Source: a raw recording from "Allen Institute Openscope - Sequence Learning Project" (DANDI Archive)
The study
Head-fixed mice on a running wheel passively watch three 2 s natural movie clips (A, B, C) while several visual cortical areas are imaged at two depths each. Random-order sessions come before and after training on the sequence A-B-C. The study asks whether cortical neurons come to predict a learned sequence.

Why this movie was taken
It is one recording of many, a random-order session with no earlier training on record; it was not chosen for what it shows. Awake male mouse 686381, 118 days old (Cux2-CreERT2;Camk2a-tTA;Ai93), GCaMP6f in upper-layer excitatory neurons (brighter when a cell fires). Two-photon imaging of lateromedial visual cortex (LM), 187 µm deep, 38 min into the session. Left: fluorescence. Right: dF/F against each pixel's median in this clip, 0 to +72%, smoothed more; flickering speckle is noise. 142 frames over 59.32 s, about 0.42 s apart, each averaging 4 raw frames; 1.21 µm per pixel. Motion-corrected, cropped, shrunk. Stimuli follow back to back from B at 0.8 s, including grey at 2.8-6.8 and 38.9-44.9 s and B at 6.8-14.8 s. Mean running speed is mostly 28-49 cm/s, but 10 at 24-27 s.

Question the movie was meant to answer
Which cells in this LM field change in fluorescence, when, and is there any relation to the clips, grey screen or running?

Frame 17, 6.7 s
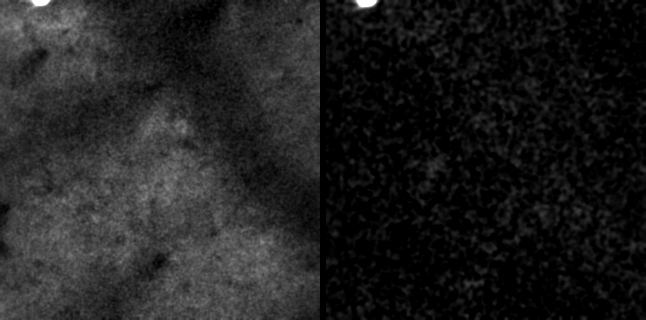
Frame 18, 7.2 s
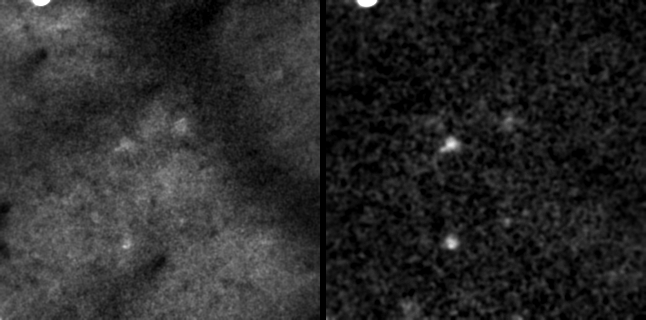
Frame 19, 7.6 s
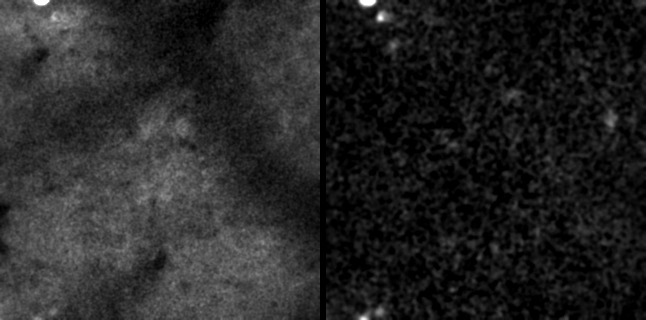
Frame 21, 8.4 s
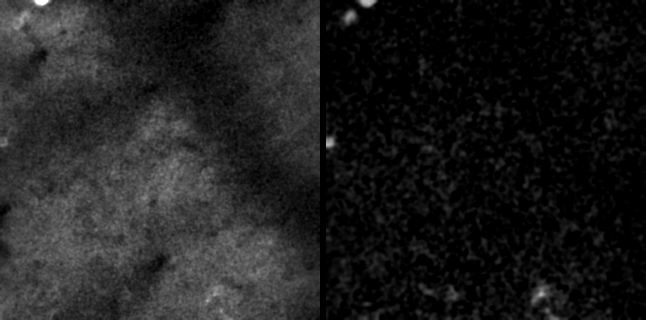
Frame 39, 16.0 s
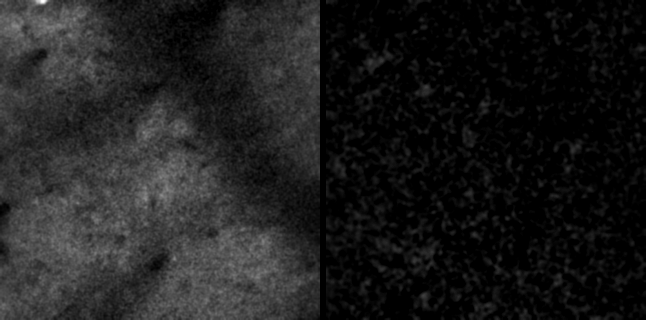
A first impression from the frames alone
A resting-bright neuron starts and stops firing about 1-2 s after the movie goes and returns. Seen: bursts begin 1-2 s into 5 of 7 complete greys and nowhere else. In the two 6.8 and 44.9 s returns of B the signal stays high for roughly another second before falling (still high at 7.6 and 45.4 s, low at 46.7 s), and after A returns at 50.9 s it is still high at 52.2 s. The fall can more than halve in about 0.8 s, so slow calcium clearance does not easily explain the delay. One burst (32.8 s) ended faster. Inference: similar lags at both switches suggest a slow intermediate such as arousal, pupil, neuromodulation or circuit integration, rather than direct visual drive. Running without visual flow is another possibility. High resting fluorescence could mean a distinct cell type, frequent firing, or high indicator expression.

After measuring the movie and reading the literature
Bright neuron starts late; slow stop mostly afterglow
In one minute of recording, one bright neuron in a mouse's visual cortex became active one to two seconds into 5 of 7 grey-screen periods, and the glow left after the movie returned is mostly explained by the calcium signal fading rather than by continued firing.

What cannot be tested comes first: this is one cell in one minute, without pupil, eye position, raw-rate spikes or an independent decay constant, so cause is open. And the only other movie of this cell, next day with the mouse nearly still, does not repeat the pattern: one 14% event, at grey +1.3 s, in eight complete grey runs.

The claim has two halves. The late start survives. The cell is cut by the edge and clipped by the display, but a clipping-aware trace agrees with never-clipped pixels (r = 0.98), and motion is negligible. Bursts begin about 1-2 s into 5 of 7 complete greys; 12 of 14 increments fall in grey. Label permutation gives p about 0.002, circular shift 0.03, for a cell picked for this pattern. It is not a clock error: a second grey cell in the field rises within 0.6 s in 8 of 8 greys. Averaging four raw frames blurs times by at most 0.42 s.

The late stop is mostly decay. With tau 1.25 s no added firing is needed between 0.2 and 1.35 s after four returns, but that constant comes partly from the same decays. With shorter constants, which the smallest burst would allow, 12-32% of the grey rate remains. A test free of the constant compares early and late decay after return. On the clipping-aware trace they match (0.76 and 0.83 per s); on the unclipped pixels early is slower (0.76 and 1.29), mainly a point against me at the 44.9 s return. One injected frame of full-rate firing would give about 0.3, which the means exclude. So sustained full firing for a second is unlikely, a weak tail is possible, and frames stamped at the 44.9 and 50.9 s returns may hold up to 0.4 s of movie-time firing. The reader's fast-fall argument fails, since equally fast halving occurs in grey.

In another mouse, one V1 resting-bright cell fired late in 3 of 5 greys, once at rest; it was found by scanning 30 ROIs. Three other resting-bright cells do not fit, so brightness is not a marker.

The nearest known result is PMC12094227: STIM-OFF units in visual cortex, step-like or gradually rising, the latter inactivating rapidly at stimulus onset. PMC13496207 shows passive, naive ramp-up excitatory cells. The record reports nothing of this. The best reading, a slow stimulus-suppressed cell, is inferred. What is left as new is one example in LM after natural movies.

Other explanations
1. Symmetric slow switch (arousal, pupil, neuromodulation) with about 1 s of full firing after return: against, one injected full-rate frame already slows early decay to 0.29-0.32 per s against 0.76 seen. A weak, fading tail up to about a third of the grey rate is not excluded if tau is 0.6-0.75 s. About 12%.
2. A slow state variable acting at the start only: not excluded, no pupil data. About 25%.
3. Running without visual flow, or mismatch: fits running here and near-silence next day, but day and session stage are confounded, the cell had one event at rest, and the V1 cell's third event came at speed 0. About 20% as driver, may act as gain.
4. Fast offset or luminance transient: y264 x30 does this; the bright cell starts later and fires anew deep in long greys. About 5%.
5. Chance bursts: p about 0.002 and 0.03, but the cell was chosen for this pattern. About 12%.
6. Motion, clipping, neuropil, frame averaging: shifts tiny, unclipped pixels agree, dendrites light up together. Averaging 4 raw frames blurs times by up to 0.42 s, too little to make the 1-2 s starts. About 2%.
7. High or abnormal indicator expression: may explain brightness and slow decay, not grey timing.
Percentages overlap because 2 and 3 can combine with the best explanation.

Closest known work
Nearest: PMC12094227 (opened, passages), spiking in mice in a change-detection task. Visual-cortex STIM-OFF cluster 4 is step-like OFF/ON; cluster 5 rises gradually in the interval or omission, peaks at stimulus onset, then rapidly inactivates. Same: slow rise, quick stop, fast and slow grey kinds. Differs: 250 ms images, task, electrophysiology.
PMC13496207 (opened, passages): two-photon, passive; stimulus-inhibited ramp-up cells (17-43% of VIS excitatory cells by paradigm), also in naive mice, read as relaxation after the stimulus-evoked state. Differs: brief audiovisual stimuli, 0.5-2.5 s gaps in the passages read, no overt running.
PMC7043888 (opened, passages): gap ramping in VIP cells, rare in excitatory cells. Differs in task and cell type.
PMC5030095 (opened, passages): locomotion modulates excitatory V1 cells in grey and gratings more than in darkness; the passages read do not address lag after movie offset.
PMC7591255, PMC11787536: abstracts only.
Left as new: only this example, in LM, after 2 s natural movies, in a resting-bright cell.

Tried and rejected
Raw ROI means rejected for clipping; rim and dendrite means carry local neuropil (bumps about 1 s into B) and were not used for timing. Tests that could not be run: full-session alignment, raw-rate deconvolution, pupil and eye position, running gating (the only slow period, 24-27 s, is all movie; the weak grey at 26.9 s follows it, but 16.8 s was weak at high speed). An independent decay constant could not be had: grey falls mix firing and decay. ROI scan (27-34 per movie): 4 ROIs at uncorrected p < 0.01 in the main movie, 0-2 in each other. Brightness as the class marker: not consistent.

